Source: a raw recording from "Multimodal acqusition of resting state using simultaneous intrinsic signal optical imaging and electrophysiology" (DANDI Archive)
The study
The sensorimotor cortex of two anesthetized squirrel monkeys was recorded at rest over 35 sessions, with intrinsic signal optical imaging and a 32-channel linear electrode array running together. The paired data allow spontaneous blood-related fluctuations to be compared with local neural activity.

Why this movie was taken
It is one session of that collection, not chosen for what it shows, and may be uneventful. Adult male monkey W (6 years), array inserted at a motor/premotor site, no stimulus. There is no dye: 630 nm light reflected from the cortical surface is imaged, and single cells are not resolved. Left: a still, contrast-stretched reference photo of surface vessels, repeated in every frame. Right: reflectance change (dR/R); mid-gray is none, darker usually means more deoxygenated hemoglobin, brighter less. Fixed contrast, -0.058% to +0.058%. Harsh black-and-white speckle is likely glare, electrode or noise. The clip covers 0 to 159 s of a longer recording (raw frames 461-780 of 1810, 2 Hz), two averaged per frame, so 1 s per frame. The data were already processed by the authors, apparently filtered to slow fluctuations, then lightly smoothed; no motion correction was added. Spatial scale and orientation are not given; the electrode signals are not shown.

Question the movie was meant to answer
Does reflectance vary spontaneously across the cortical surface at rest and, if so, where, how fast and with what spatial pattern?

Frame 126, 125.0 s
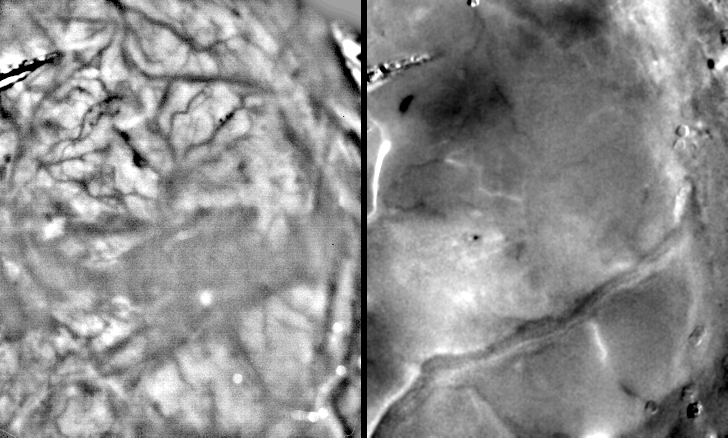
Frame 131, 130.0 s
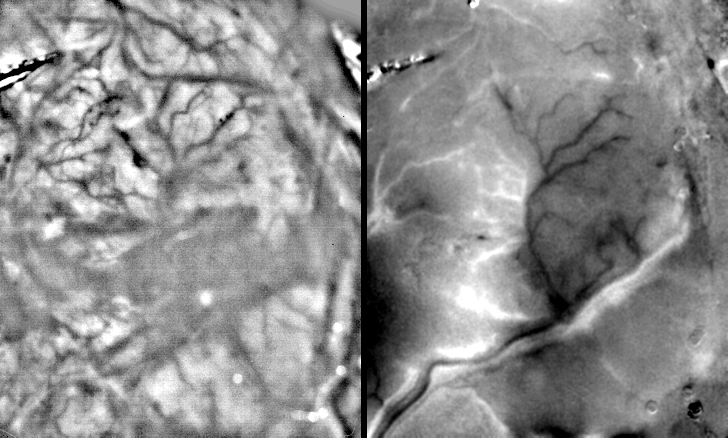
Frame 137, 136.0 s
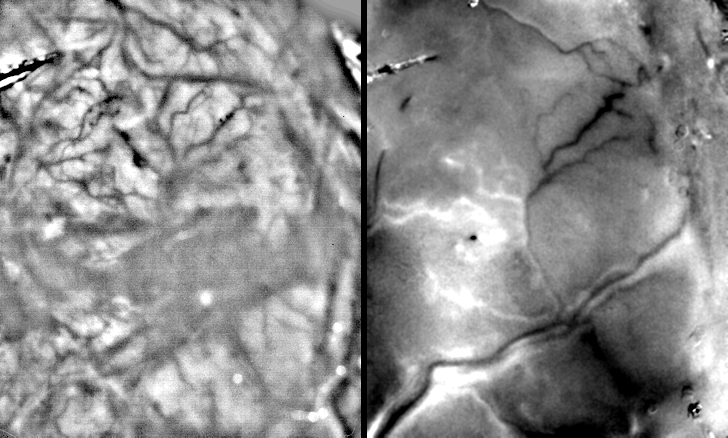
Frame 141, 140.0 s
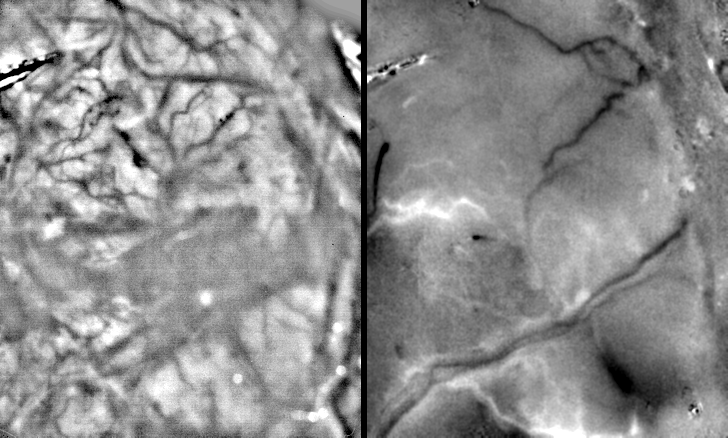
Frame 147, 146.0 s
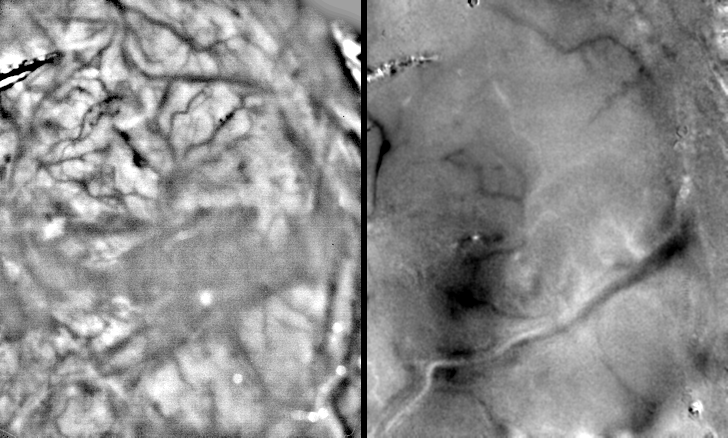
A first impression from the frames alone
One oxygenation swing crosses the territory like a travelling wave: bright front in from the outer margin, dark phase following. Seen in frames: brightness starts at the outer margin (119-122 s) and fills the lower half (124-127 s). By 130 s the margin is already dark while the brightness sits near the rim and fine branches. At 136 s it is concentrated under the upper trunk, at 140 s only that trunk stays bright, and by 145 s the tissue is dark. The notes describe the entry and the loss separately; together they look like a leading and a trailing edge crossing in order. A similar bright entry occurs at 4-13 s, but the tissue beside the rim then darkens first, so direction is not fixed. Inference: successive arteriolar domains are recruited in a phase gradient, rather than one supply switching. Caveat: the margin may carry an optical signal, and summing two standing patterns with different phases can imitate travel.

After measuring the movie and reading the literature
Apparent oxygen wave is probably two out-of-step patches
In one event in one monkey, a brightening that seemed to sweep across a patch of resting cortex is probably two neighbouring areas changing on different schedules, because the return to dark jumps at their border and does not sweep across.

The full unfiltered recording, the same site in another session, vessel diameters and electrode signals are needed to settle the cause, and none was available. What follows concerns one event in one territory of one movie.

The first reader saw an oxygenation swing cross a patch of cortex left of a curved vessel rim, a bright front entering from the outer margin and a dark phase following, and inferred arteriolar domains recruited in sequence.

The leading half is right. Zero crossings step from 117 s at the left edge to 124 s near the rim, and the inward order holds in about 17 of 25 combinations of band and threshold. The trailing half is wrong. The margin goes dark at 125-127 s; then the time of darkening jumps at x~50 to about 141 s and stays flat. That jump, at least 13 s, appears in 25 of 25 combinations. The margin stays bright for 8-11 s, the interior for 16-21 s. A wave passing through would carry one time course with growing delay.

Correlation maps show a margin area and an inner area with vessel-bounded edges. Two fixed patterns reproduce both edges and carry 85% of the event. A single delayed signal carries 77-81%, and given freedom it chooses a step in lag between the areas, not a gradient. Over the clip the areas have no fixed relation: together in the first half (r=0.68), opposed in the second (r=-0.66), and their best lagged match is no better than for unrelated signals (P=0.48).

Several results cut the other way. Two components cannot exclude a wave, and the margin over the delay model is small. The first-half synchrony shows the areas are not always separate. Imaginary coherence is somewhat raised (p=0.066). Inside the inner area delays do improve the fit, with a 2 s lag toward the upper branches in the second half but none in the first. The held-out mixing test could not tell waves from patches.

Processing could contribute. The data are narrow-band and the frame mean is almost constant in all six movies, consistent with removal of a global signal, which can make areas oppose each other. The clip is 160 s of about 905 s. Ordered onsets come cheaply: 61% of surrogates held at least one, only 1 of 5 upward and 0 of 5 downward events here were graded, and 0 of 5 other movies showed a clear excess.

The likeliest reading, about 75%, is two neighbouring areas out of step; that they are supply domains is inference, and the margin may be optical. Coherent arterial waves are already described in anaesthetised rats (PMC12715225). Nothing here adds a new phenomenon. No source paper was found.

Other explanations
1) Travelling wave or sequential recruitment of arteriolar domains. For: graded onset over ~7 s; second-half margin-centre r=0.56 at +12 s. Against: stepped offset 25 of 25, twofold difference in duration, zero-lag synchrony in the first half, no excess over surrogates. About 12%.
2) Small lag inside the inner area, centre to upper branches, added to the main explanation. For: both edges lag the same way in this event (121.5 to 123.7 s; 139.9 to 142.8 s); second-half r=0.91 at +2 s; delays improve the fit for x>=50. Against: first half peaks at lag 0 (r=0.55), some crossings reverse (84.9 to 81.4 s, 18.2 to 16.9 s), and a third fixed area would do the same. About 30%; it does not rescue a wave crossing from the margin.
3) Margin signal optical or non-tissue. For: it lies on the frame edge and is smooth. Against: sharp stop at a vessel, little relation to other edge regions (r -0.10 to 0.28). About 25%, unresolved; also no wave.
4) Processing. Narrow band and near-zero frame mean suggest band-pass filtering and possibly removal of the global signal, which can make areas oppose each other and create chance lags. It could account for part of the second-half opposition.
5) Motion: the territory's change is broad and not edge-like; unlikely.

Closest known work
Nearest opened: PMC12715225 (passages): anaesthetised rats, optical imaging plus electrodes; vasomotion near 0.1 Hz as a travelling wave along middle cerebral artery branches, proximal leading by 0.95 s on average, 4.1 mm/s in a slow example. Same: spontaneous haemodynamics under anaesthesia. Different: coherent repeating wave along arteries; here one ordered onset, no ordered offset, slower fluctuations. Nothing is left here as a new phenomenon.
PMC12159494 (opened at passages): rat neuroinflammation, functional ultrasound; localised oscillations propagating at 0.1-0.8 mm/s. Same: slow local propagation claimed. Different: repeated waves, disease model.
PMC7615062 (opened, little text retrieved; abstract opening): MEG travelling waves explained by two discrete sources. Same logic, different signal and mixing.
Broggini 2024 (PMC11257831) and Rayshubskiy 2014 (PMC3961585): tried, not in the collection; seen only as titles in the reference list of PMC12715225.

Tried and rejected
Held-out mixing weights (fit 0-104 s, predict 105-159 s) matched crossings within 1 s except at x 40-60 (offset predicted 139, observed 130); rejected because synthetic 5-8 s waves pass equally well. A straight-line slope of crossing time against x over the whole mask was useless (outlier crossings), so column medians were used. Registration of other W sessions failed. The surrogate event count has limited power: an injected strong wave gave 6 of 6 graded against a surrogate mean of 3.1; the real band gave 1 of 9 against 1.6. My earlier statement of weak whole-clip opposition (r=-0.35) hid a change from +0.68 to -0.66 between halves and is corrected.

